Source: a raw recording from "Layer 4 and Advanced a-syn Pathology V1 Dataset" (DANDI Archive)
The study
Alpha-synuclein preformed fibrils, which seed Lewy-like aggregates, were injected into mouse primary visual cortex (V1). Neuronal calcium was then imaged in vivo to follow layer 4 activity (3-6 months after injection) and activity at an advanced stage of pathology in other mice.

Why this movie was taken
It is one of many runs across mice and ages. Live Scnn1a-Cre:GCaMP8s mouse 1160, V1, 3 months after injection; the file does not say whether it received fibrils or was a control. Two-photon imaging of GCaMP8s, mainly in layer 4 excitatory neurons: brighter when they fire; aggregates are not labelled. The run is labelled DG, read as drifting gratings; stimulus times are not stored. Left: fluorescence. Right: same field, dF/F against each pixel's 30th percentile, black 0% to white +71%; fine speckle is noise, embossed edges are tissue motion. Raw frames 771-1370 of 1500 at 10 Hz, averaged in fours (0.4 s per frame; 0-59.6 s), so faster changes are blurred. Rigidly aligned, smoothed, fixed contrast; no bleaching correction. Scale not recorded; orientation may be rotated or mirrored.

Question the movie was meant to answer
Which labelled cells, if any, change in calcium signal during the visual stimulation run, when and where, and are changes isolated or shared across the field?

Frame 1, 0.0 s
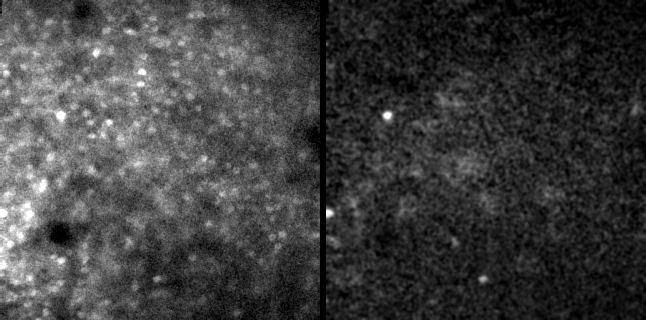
These are layer 4 excitatory neurons of mouse V1, packed closely as small round somata among axons and dendrites that also carry GCaMP8s, with unlabelled round gaps that are probably blood vessels crossing the plane. Layer 4 is the main cortical target of visual thalamic input. When a neuron fires, calcium enters through voltage-gated channels, binds the sensor and raises its fluorescence, then is pumped out or buffered. In other mice, around 90% of layer 4 neurons respond to drifting gratings, many with a preferred orientation or direction (PMC7092962), so gratings should recruit changing subsets of cells. The study asks whether fibril-seeded alpha-synuclein pathology alters this activity, but this mouse's treatment is not given and aggregates are invisible here.

At this moment activity is sparse. One soma between the two vessel-like gaps is far above its own baseline, a second at the edge of the field beside the lower gap is similarly active, and a third, farther away, is more weakly raised. Several other somata look bright in raw fluorescence yet show little dF/F, so they probably have high sensor expression or resting calcium rather than current firing. Faint, cloudy rises in mid-field may be neuropil, out-of-focus activity or slight motion. Without stimulus times, the active cells cannot be called visually driven.

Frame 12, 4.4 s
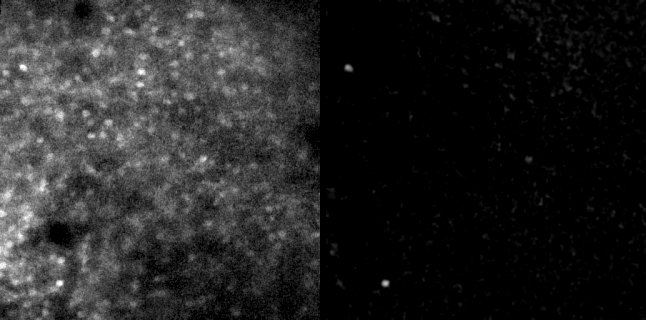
Activity passes from one small set of layer 4 neurons to another. The soma between the vessel-like gaps falls from its strong peak through a weak, lingering signal to near background by 4.4 s. GCaMP8s has a half-decay of about 0.2 s in mouse brain (PMC10060165), so its firing probably tapered off. The active edge cell and the distant weak cell fade sooner. From about 1.2-1.6 s several scattered somata rise modestly, including a near neighbour of the first cell and one far across mid-field that stays faintly raised. Then two widely separated neurons become strong with different onsets. One near the edge on the upper gap's side climbs slowly from about 2.0 s to a peak at 3.6 s. One just beyond the lower gap rises within about 0.8 s and holds a plateau from 3.2 to 4.0 s. Both remain active at 4.4 s. Their overlap could reflect shared input, perhaps a grating both prefer, but the unequal onsets also fit coincidence.

Background dF/F also swings across the whole field, high at 1.6 s and low at 2.4 and 4.4 s. Neuropil activity, axial motion or blood-volume changes could cause this, so weak cells may be hidden now.

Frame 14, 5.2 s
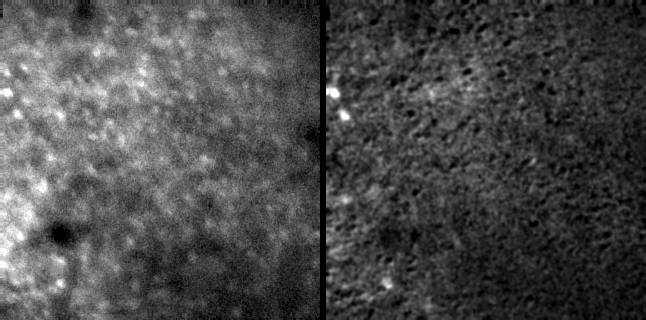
Activity passes to two neighbouring layer 4 neurons as the brain moves. Both begin to rise at 4.8 s, before the main blur: the one at the edge of the field on the upper gap's side clearly, its close neighbour faintly. Both are very strong by 5.2 s. That head start and their compact somata point to real bursts of firing, although motion at 5.2 s distorts their size and brightness. They may share input, though two cells cannot show that. Of the earlier pair, the neuron near these two fades by 4.8 s and is lost by 5.2 s, while the one beyond the lower gap stays raised but smeared.

At 5.2 s somata blur and dF/F gains embossed edges across the field, so the tissue has shifted, perhaps because the mouse moved. Background dF/F had already begun to rise at 4.8 s with little blur, so arousal- or stimulus-related neuropil activity could contribute, but a change of focal plane could produce the larger rise at 5.2 s, so it is not evidence of shared firing.

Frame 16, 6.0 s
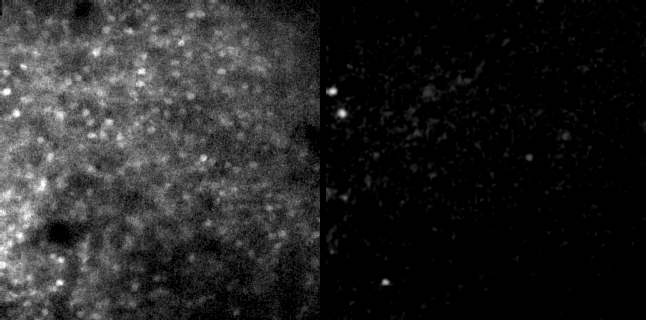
The two neighbouring layer 4 neurons at the field edge stay active as the tissue settles back into focus, which supports real firing in both rather than an effect of motion. At 5.6-6.0 s both remain compact and stand out from their surroundings as much as they did at 5.2 s. Their lower dF/F at 6.0 s therefore comes largely from the fall of the field-wide background, and spiking has probably continued. The neuron beyond the lower gap also remains raised, more than 2 s after its plateau near 3.2-4.0 s. Continued or repeated spiking would explain this better than one brief burst.

Background dF/F collapses to near or below baseline as the somata sharpen by 6.0 s. This timing favours focal displacement as the main cause of the earlier field-wide rise, though fading neuropil activity could contribute. Against the quiet background, a small distant soma is weakly raised; it has been faintly visible on and off since about 1.6 s. A faint mid-field haze remains, perhaps neuropil or out-of-focus cells. Clear activity is still confined to a few neurons.

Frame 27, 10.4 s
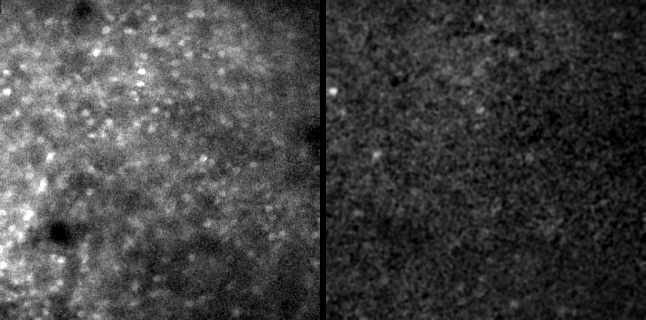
The burst in the neighbouring edge neurons winds down unequally, and firing passes on to other layer 4 cells. The neuron farther inside the field drops to a faint signal by 7.6 s, so its spiking probably slowed and calcium was cleared. The one right at the edge weakens to a plateau that lasts to 10.4 s. Its dip at 9.6 s and stronger look at 10.4 s partly follow the field-wide background, so only modest renewed firing is likely. The neuron beyond the lower gap recovers briefly at 7.2 and 8.8 s within a slow decline and is lost in the background by 10.4 s; this points to tapering, repeated spikes rather than clearance alone. A soma near the upper gap rises briefly around 8.0 s. One in mid-field fires from 9.6 s, is clearest at 10.0 s and is weakening by 10.4 s. Another between the two gaps, faint from about 8.0 s, is clear by 10.4 s.

Background dF/F rises at 7.6-8.4 s, falls by 9.6 s and rises again by 10.0 s while most somata stay sharp. Shared neuropil activity is therefore possible, but soma-sized dark spots at 10.4 s hint at slight axial motion, so coordinated firing is not established.

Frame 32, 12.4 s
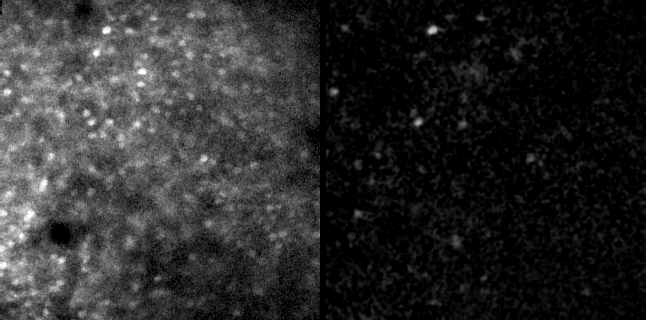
Firing shifts to a larger, scattered set of layer 4 neurons. The soma between the two gaps holds its signal through 11.2 s and then fades, while the edge neuron stays modestly raised, probably through continued sparse spiking. Two mid-field neurons rise together at 10.8 s; one strengthens by 12.0 s while the other holds roughly steady and then dims. A soma farther across the upper field and one beside the lower gap are also active from about 10.8-11.2 s and last into 12.0 s. A soma beside the upper gap climbs from about 10.8 s to a strong signal at 12.4 s, and a diffuse spot beyond the lower gap appears at about 12.0 s. These overlapping but unequal time courses would fit a common input weighted differently in each cell, though coincidence remains possible.

A patch of haze in the upper mid-field swells by 11.6 s and remains faintly at 12.4 s, probably local neuropil or out-of-focus somata. Background dF/F collapses abruptly at 12.4 s without obvious refocusing, so blur alone cannot explain this swing. Quiet somata do not brighten and dim in proportion to it, which makes a simple change in imaging gain less likely and leaves a shared neuropil decline or other diffuse light as candidates.

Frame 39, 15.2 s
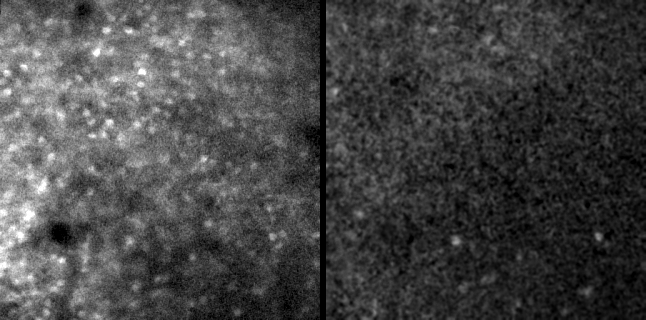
Firing becomes scattered again as the neurons that peaked at 12.4 s decline. The soma beside the upper gap fades after 12.4 s but stays raised at 13.6 s, while an active neuron in the cluster midway between the gaps drops sharply by 12.8 s. The diffuse spot beyond the lower gap now resolves into a compact soma. It strengthens by 13.2-13.6 s and stays active through 15.2 s, which suggests continued spiking. The mid-field soma that fired near 10.0 s is active again at 13.6-14.8 s, and another toward the top of the field is raised over the same time. A neuron in the far corner beyond the lower gap joins at 13.6 s, is clearest near 14.8 s and then weakens as another, farther from the gap, rises at 14.8 s and persists. Their staggered onsets argue against one synchronous event, though a changing stimulus could recruit them in turn.

Background dF/F jumps at 13.2 s as somata blur and falls as they sharpen, so that swing is probably motion. The rise at 14.8 s comes with little blur, so shared neuropil activity remains possible, but dark patches by 15.2 s still suggest slight displacement.

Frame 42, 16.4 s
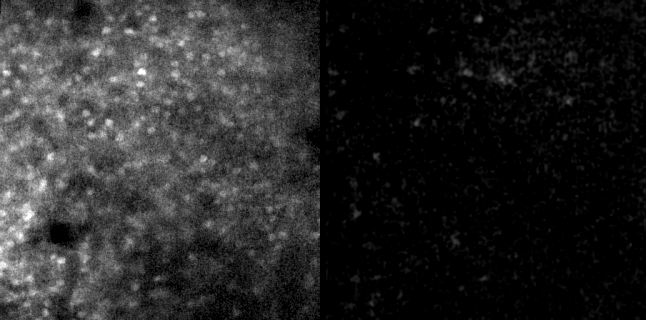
Layer 4 activity dwindles beyond the lower gap while brief firing appears elsewhere. The compact soma just beyond that gap fades steadily from 15.2 s and is barely detectable by 16.4 s, and the two more distant neurons on that side are lost by about 16.0 s, consistent with firing stopping and calcium being cleared. A soma in the cluster midway between the gaps appears abruptly at 15.6 s, then weakens by 16.0 s, a time course that fits a short burst better than sustained spiking. Another, near the upper edge of mid-field, is clearest at 16.0 s and still raised at 16.4 s. The upper mid-field haze also returns from 15.6 s, with compact spots that suggest somata within or near it.

Background dF/F falls in steps to near or below baseline while many somata stay recognisable. Declining neuropil activity could contribute, but raw fluorescence dims too, so axial drift or a brightness change remains possible; this fall is not evidence of shared silencing.

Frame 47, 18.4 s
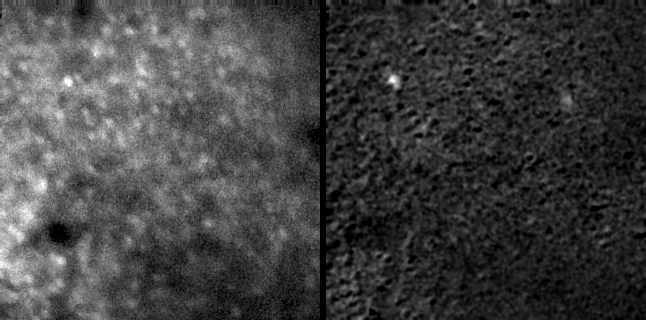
Layer 4 falls nearly silent, then one neuron fires strongly as the tissue begins to move. The upper-edge soma and most of the weak cells active at 16.4 s fade by 16.8 s, leaving little above baseline except a compact spot within the upper mid-field haze at 17.2 s, probably one soma. A neuron between the gaps, closer to the upper one, then rises abruptly at 17.6 s while its neighbours are still sharp, is strongest near 18.0 s and stays high at 18.4 s. Its onset before the blur supports a real burst, probably with continued spiking. A distant soma on the opposite side is weakly raised at 17.6 and 18.4 s, but motion makes its time course uncertain.

Background dF/F also jumps at 17.6 s, before the clear blur and embossing of 18.0-18.4 s. Neuropil activity linked to a stimulus or to arousal before movement could explain this, but so could a slight axial shift or brightness change. Clear somatic firing remains isolated.

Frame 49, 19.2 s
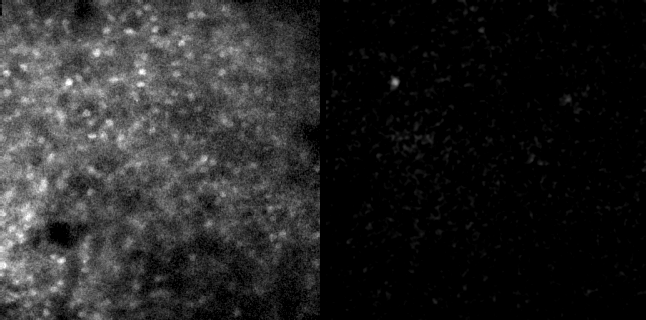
The bursting layer 4 neuron between the gaps passes its peak, and its firing is probably slowing while calcium is cleared. It stays strong and compact at 18.8 s as the somata snap back into focus, then is clearly weaker but still raised at 19.2 s, about 1.6 s after onset. Its survival through refocusing confirms a real somatic signal, and its duration suggests several spikes or repeated firing rather than one brief event. The distant soma on the opposite side also remains faintly raised after the tissue settles, so its weak activity was probably not created by motion alone.

Background dF/F collapses at 18.8 s as sharpness returns, which favours displacement as the main cause of the 18.0-18.4 s rise. It falls further by 19.2 s while somata stay sharp and raw fluorescence dims, so fading neuropil activity, slight axial drift or a brightness change may contribute. No other soma is convincingly recruited, so activity remains isolated.

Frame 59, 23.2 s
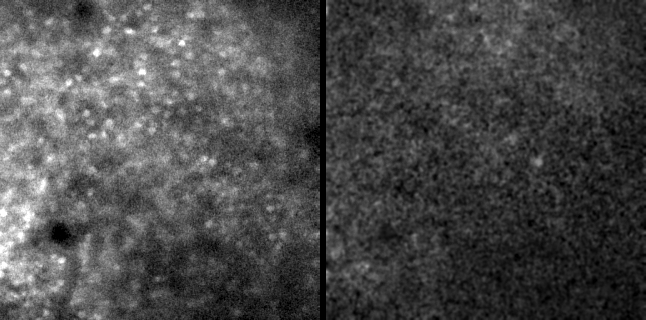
The long-bursting layer 4 neuron between the gaps falls quiet while other widely spaced cells fire briefly. It is still raised at 20.0 s, weakens at 20.4 s and is nearly lost by 21.2 s, more than 3 s after onset, so spiking probably tapered before calcium was cleared. A soma at the edge beside the lower gap, at the site active at 0 s, has risen by 19.6 s and one at the opposite edge by 20.0 s; both fade by 21.2 s. Their overlap could reflect shared input, but two cells cannot establish it. A soma beside the upper gap is raised at 20.0 s and again at 21.6-22.0 s, and is faint by 22.4 s, when a compact spot also stands out in the upper mid-field haze.

Background dF/F collapses at 20.4 and 22.4 s, yet these somata remain visible, so their signals are not simply the field-wide swing. By 23.2 s the background rises strongly while most somata are still sharp, so blur alone does not explain it; shared neuropil activity or a slight axial shift could. One mid-field soma stands out modestly, but weak firing elsewhere may be hidden.

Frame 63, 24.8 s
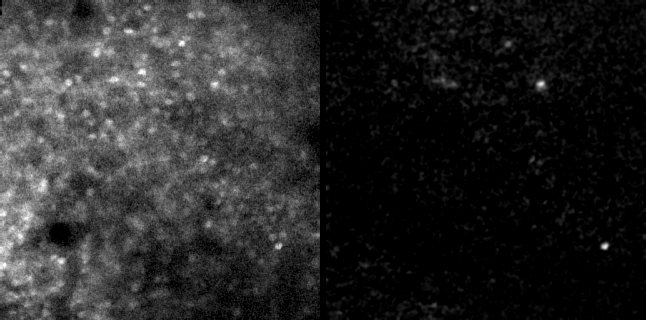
Two widely separated layer 4 neurons fire as the tissue settles from another displacement. The first, far across the field from the lower gap, is strong by 24.4 s and stays compact at 24.8 s. Its neighbours are blurred at 23.6-24.0 s, so its true onset may be hidden. The second, in the upper field on the side away from the gaps, is only faint at 24.4 s but strong by 24.8 s, after focus has returned, so motion cannot easily explain its rise. The offset probably reflects separate bursts, or a common input reaching the two cells differently.

Weak activity persists in the upper mid-field haze, where a pair of spots peaks at 24.0 s and outlasts the motion, and in a nearby soma. The mid-field soma of 23.2 s fades by 24.4 s.

Background dF/F falls as somata sharpen, then drops further at 24.8 s with little change in focus. Displacement explains the first fall, but fading neuropil activity or a brightness change may add to the second.

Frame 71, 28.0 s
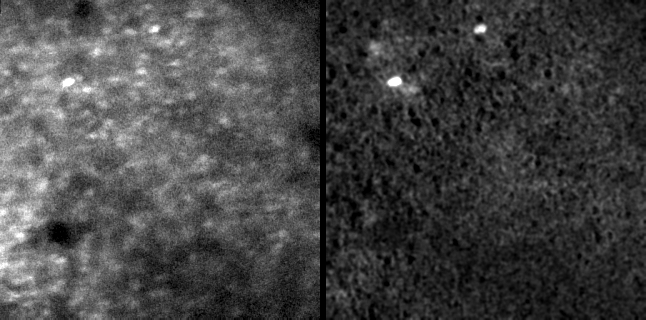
Layer 4 passes through a near-silent spell, then two neurons fire strongly as the tissue begins to move again. The earlier pair declines together, weaker at 25.2 s and only faint by 26.0-26.4 s, which fits their bursts ending and calcium being cleared. A soma between the gaps, nearer the upper one, is at background at 26.8 s, faint at 27.2 s and very strong by 27.6 s. Slight smearing has already begun by 26.8 s, but the rise is confined to one compact soma and far exceeds any change in its neighbours, so this is a real burst that starts with or just after the first movement. It lies where the 17.6 s burst occurred and is probably the same cell. A second neuron, in the upper mid-field, is faint at 27.6 s and strong at 28.0 s, when motion may distort its size. The stagger could reflect shared input or arousal linked to the movement, but two cells cannot show it.

Haze beside the first neuron and a soft patch toward the upper gap could be neuropil or out-of-focus cells. Background dF/F bottoms out near 25.6-26.0 s with somata in focus, then climbs through the mild smearing to a higher level as blurring worsens at 28.0 s, so displacement may explain part of the swing.

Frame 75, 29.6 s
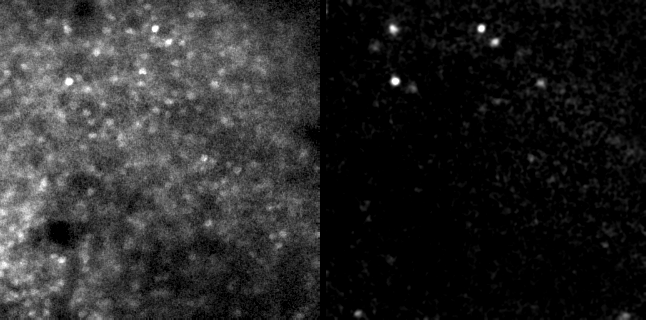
Firing now spreads to a few more layer 4 neurons while the original pair keeps going. The burst between the gaps and the one in the upper mid-field stay strong through the motion and are round and compact when focus returns at 29.6 s. This confirms both as somatic and suggests continued spiking for at least 1.6-2 s. A close neighbour of the upper mid-field cell appears by 28.8 s, and a soma beside the upper gap climbs from faint then to strong at 29.6 s. Both onsets overlap motion, but both cells outlast it, so they are probably firing. Staggered recruitment in one region would fit shared visual or arousal-related input, though it does not prove it. The haze beside the first neuron peaks near 28.4 s as a soft spot, probably a weakly active or slightly out-of-focus soma.

Background dF/F stays high even when focus partly recovers at 28.4 s, then collapses as somata sharpen at 29.6 s. Displacement is a major cause, with neuropil possible. Against the quiet background, three weaker cells emerge: one far across the upper field at the site of the 24.8 s burst, probably the same neuron firing again, one at the far corner from 28.8 s, and one at the edge beyond the lower gap.

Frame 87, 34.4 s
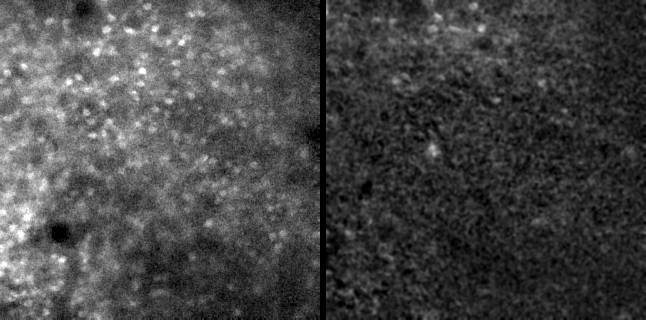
The layer 4 bursts wind down at different rates. The soma beside the upper gap drops sharply by 30.4 s, so it probably fired only briefly. The neuron between the gaps and the upper mid-field pair fade over several seconds, and the first is still raised at 33.6 s, about 6 s after its onset. That greatly outlasts GCaMP8s clearance after one burst, so spiking probably tapered gradually. A few cells replace them briefly: a neuron at the field edge beside the lower gap, at a site active twice before, is clear from 31.6 to 32.4 s with a weaker neighbour, and an upper mid-field soma is modestly raised at 32.4-32.8 s.

By 33.6 s, a ragged patch appears at a level roughly midway between the gaps but farther into the field, and persists at 34.4 s. It lacks the compact outline of earlier active somata, so it is probably dendrites, local neuropil or an out-of-focus cell. The more central neuron of the upper mid-field pair begins to brighten again from 33.6 s, and the surrounding haze returns with several small spots that may be weakly active somata.

Background dF/F is nearly absent at 30.4 s and high at 34.4 s, when raw fluorescence also brightens. Slight embossing and a dark patch near the lower gap indicate displacement, so shared neuropil activity remains possible but unproven.

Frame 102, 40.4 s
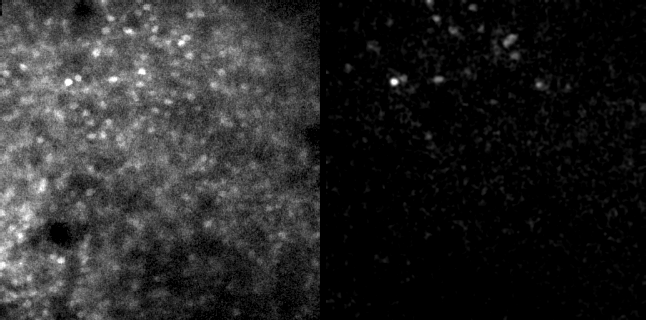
Layer 4 moves from isolated bursts to the broadest somatic recruitment seen so far. The ragged patch midway between the gaps softens by 35.2 s. A compact soma beside it appears at 35.6 s, is strong at 36.0-36.4 s and declines through 37.6 s; it is offset toward the upper gap, so it is probably a different cell. An upper mid-field neuron that had brightened again strengthens by 35.2 s, and another is strong at 37.6-38.0 s but weak by 38.8 s, fitting a short burst.

Between 38.0 and 38.8 s about a dozen somata become clearly active. The neuron between the gaps that burst at 17.6 and 27.6 s, weakly raised from 36.8 s, leads at 38.0 s with one of two cells beside the upper gap. By 38.4 s the second of these and the neuron far across the upper field that fired at 24.8 s are strong too, and another upper-field soma joins at 38.8 s. These close, slightly staggered onsets in sharp tissue suggest shared, perhaps visual, input, though stimulus timing is unknown. Their decays then diverge: the cell between the gaps stays strong at 40.4 s, probably through continued spiking, while the others weaken and a neighbouring group farther across the upper field is raised.

Background dF/F is high at 38.0 s but falls as these cells strengthen, so they are not products of a field-wide rise. Its collapse at 40.4 s, with somata sharp but raw fluorescence dimmer, could reflect neuropil decline or a brightness change.

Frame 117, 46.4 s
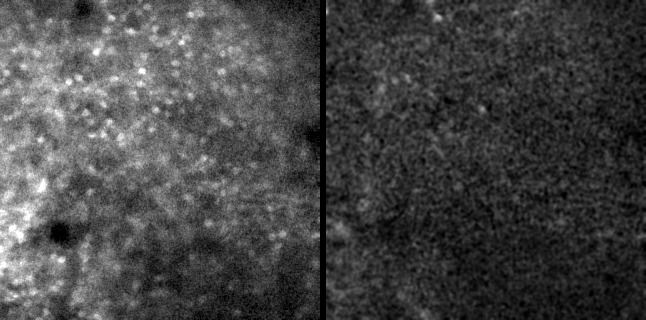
The broad recruitment of layer 4 dissolves, leaving one neuron with prolonged firing. The group across the upper field is weak by 41.6 s. The neuron between the gaps stays strong through 43.6 s, then declines over about 2 s and is only slightly raised at 45.6 s. Strong for more than 5 s from 38.0 s, and falling far more slowly than the roughly 0.2 s half-decay of GCaMP8s in mouse brain (PMC10060165), it probably kept spiking and then tapered off rather than stopping at once. Cells that started together thus differ greatly in how long they respond.

Weaker activity appears elsewhere: a soma on the near side of the lower gap and one in the upper mid-field are raised at 42.4-43.2 s. A soma beside the upper gap, one of those recruited at 38.4 s, is modestly raised again from about 43.2 s and remains so at 46.4 s. Small spots around the fading neuron at 44.4 s may be weakly active neighbours or neuropil.

Background dF/F swings repeatedly while the strong soma persists, so the two are separable. At 46.4 s the rise accompanies brighter raw fluorescence; neuropil activity is possible, but a dark spot beside a newly raised mid-field soma suggests slight displacement.

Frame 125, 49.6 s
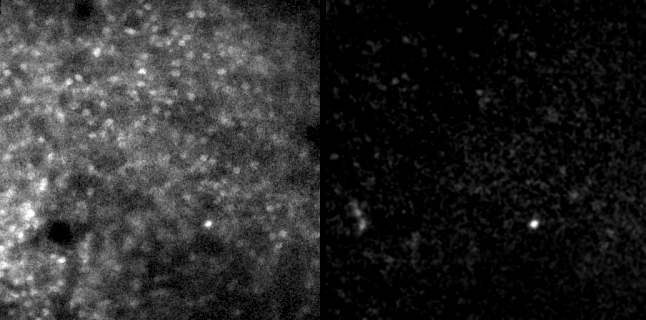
One layer 4 neuron, across the field and roughly level with the lower gap, fires strongly while few others join it. It is quiet at 48.0 s, clearly raised by 48.4 s as background dF/F falls, saturates the display by 48.8-49.2 s and remains very bright at 49.6 s. It is also obvious in raw fluorescence and stays compact, so this is a real burst, probably with continued spiking. It lies well away from the neuron that burst at 24.4 s, so it is a different cell. A mid-field soma in the upper half fires much more briefly, appearing at 48.4 s, peaking at 48.8 s and falling by 49.2 s, and the often-active neuron between the gaps is weakly raised from 48.4 s.

By 49.2 s, a few adjoining spots rise beside the lower gap and persist at 49.6 s, probably closely packed somata or local neuropil. An upper-edge soma is raised at 46.8-47.6 s, while haze spreads around the region between the gaps.

Background dF/F is high with mild blur and dark spots at 47.6 s, favouring displacement, but collapses at 49.6 s with somata sharp, so neuropil decline or a brightness change is possible.

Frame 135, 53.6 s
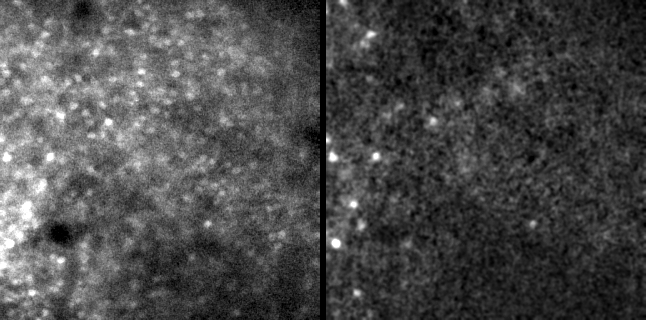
Layer 4 firing shifts from one isolated neuron to a group on the side of the field near the two gaps. The distant neuron drops sharply from 50.0 s, but a faint signal lasts to 53.6 s. Its main burst has therefore ended, probably followed by sparse spiking.

The group builds in steps. The adjoining spots near the lower gap resolve by 50.8 s into a compact soma and a weaker companion, so they were probably neighbouring cells. A neuron at the very edge of the field and another beyond the lower gap are clear at 51.6 s. A soma between the gaps, at the site active near 10.4-11.2 s, is strong by 52.0 s, and one beside the upper gap by 52.4 s. By 53.2 s two further edge neurons become very strong, and a mid-field soma joins by 53.6 s while the cell beyond the lower gap weakens. This staggered clustering fits shared, possibly visual, input with differing weights, but higher expression on that side could also favour detection.

The early members stay visible when background dF/F collapses at 52.8 s, and the two later edge neurons rise while it is still low at 53.2 s. Its return at 53.6 s, with somata still fairly sharp, may inflate all signals; neuropil activity or a brightness change could explain it.

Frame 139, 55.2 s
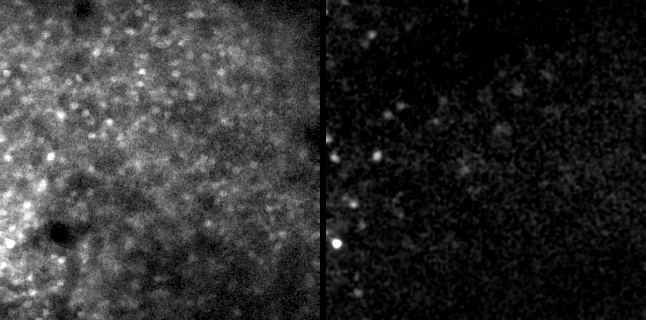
The recruited layer 4 group winds down at unequal rates, with one neuron outlasting the rest. The edge neuron beside the lower gap still saturates the display at 55.2 s, so it is probably still spiking. Two other edge neurons and the soma between the gaps stay clearly raised but weaken, while the soma beside the upper gap becomes dimmer. The mid-field soma peaks near 54.0 s and is barely detectable by 55.2 s, which fits a short burst followed by calcium clearance.

Between the gaps and mid-field, two adjoining somata are faint at 53.6 s and then fire in turn with the tissue sharp. The one nearer the upper gap peaks at 54.0 s, while its partner climbs more slowly to a peak near 54.8 s; both are still weakly raised at 55.2 s. The slower one lies where a soma was strongly active at 0 s, so it is probably the same neuron firing again. Their offset suggests separate drive or a common input weighted differently.

Background dF/F collapses from 54.8 s with somata sharp and raw fluorescence dimmer; neuropil decline or a brightness change could explain it. The group's survival shows that its 53.6 s signals were not merely background inflation, though part of each cell's fall may be shared.

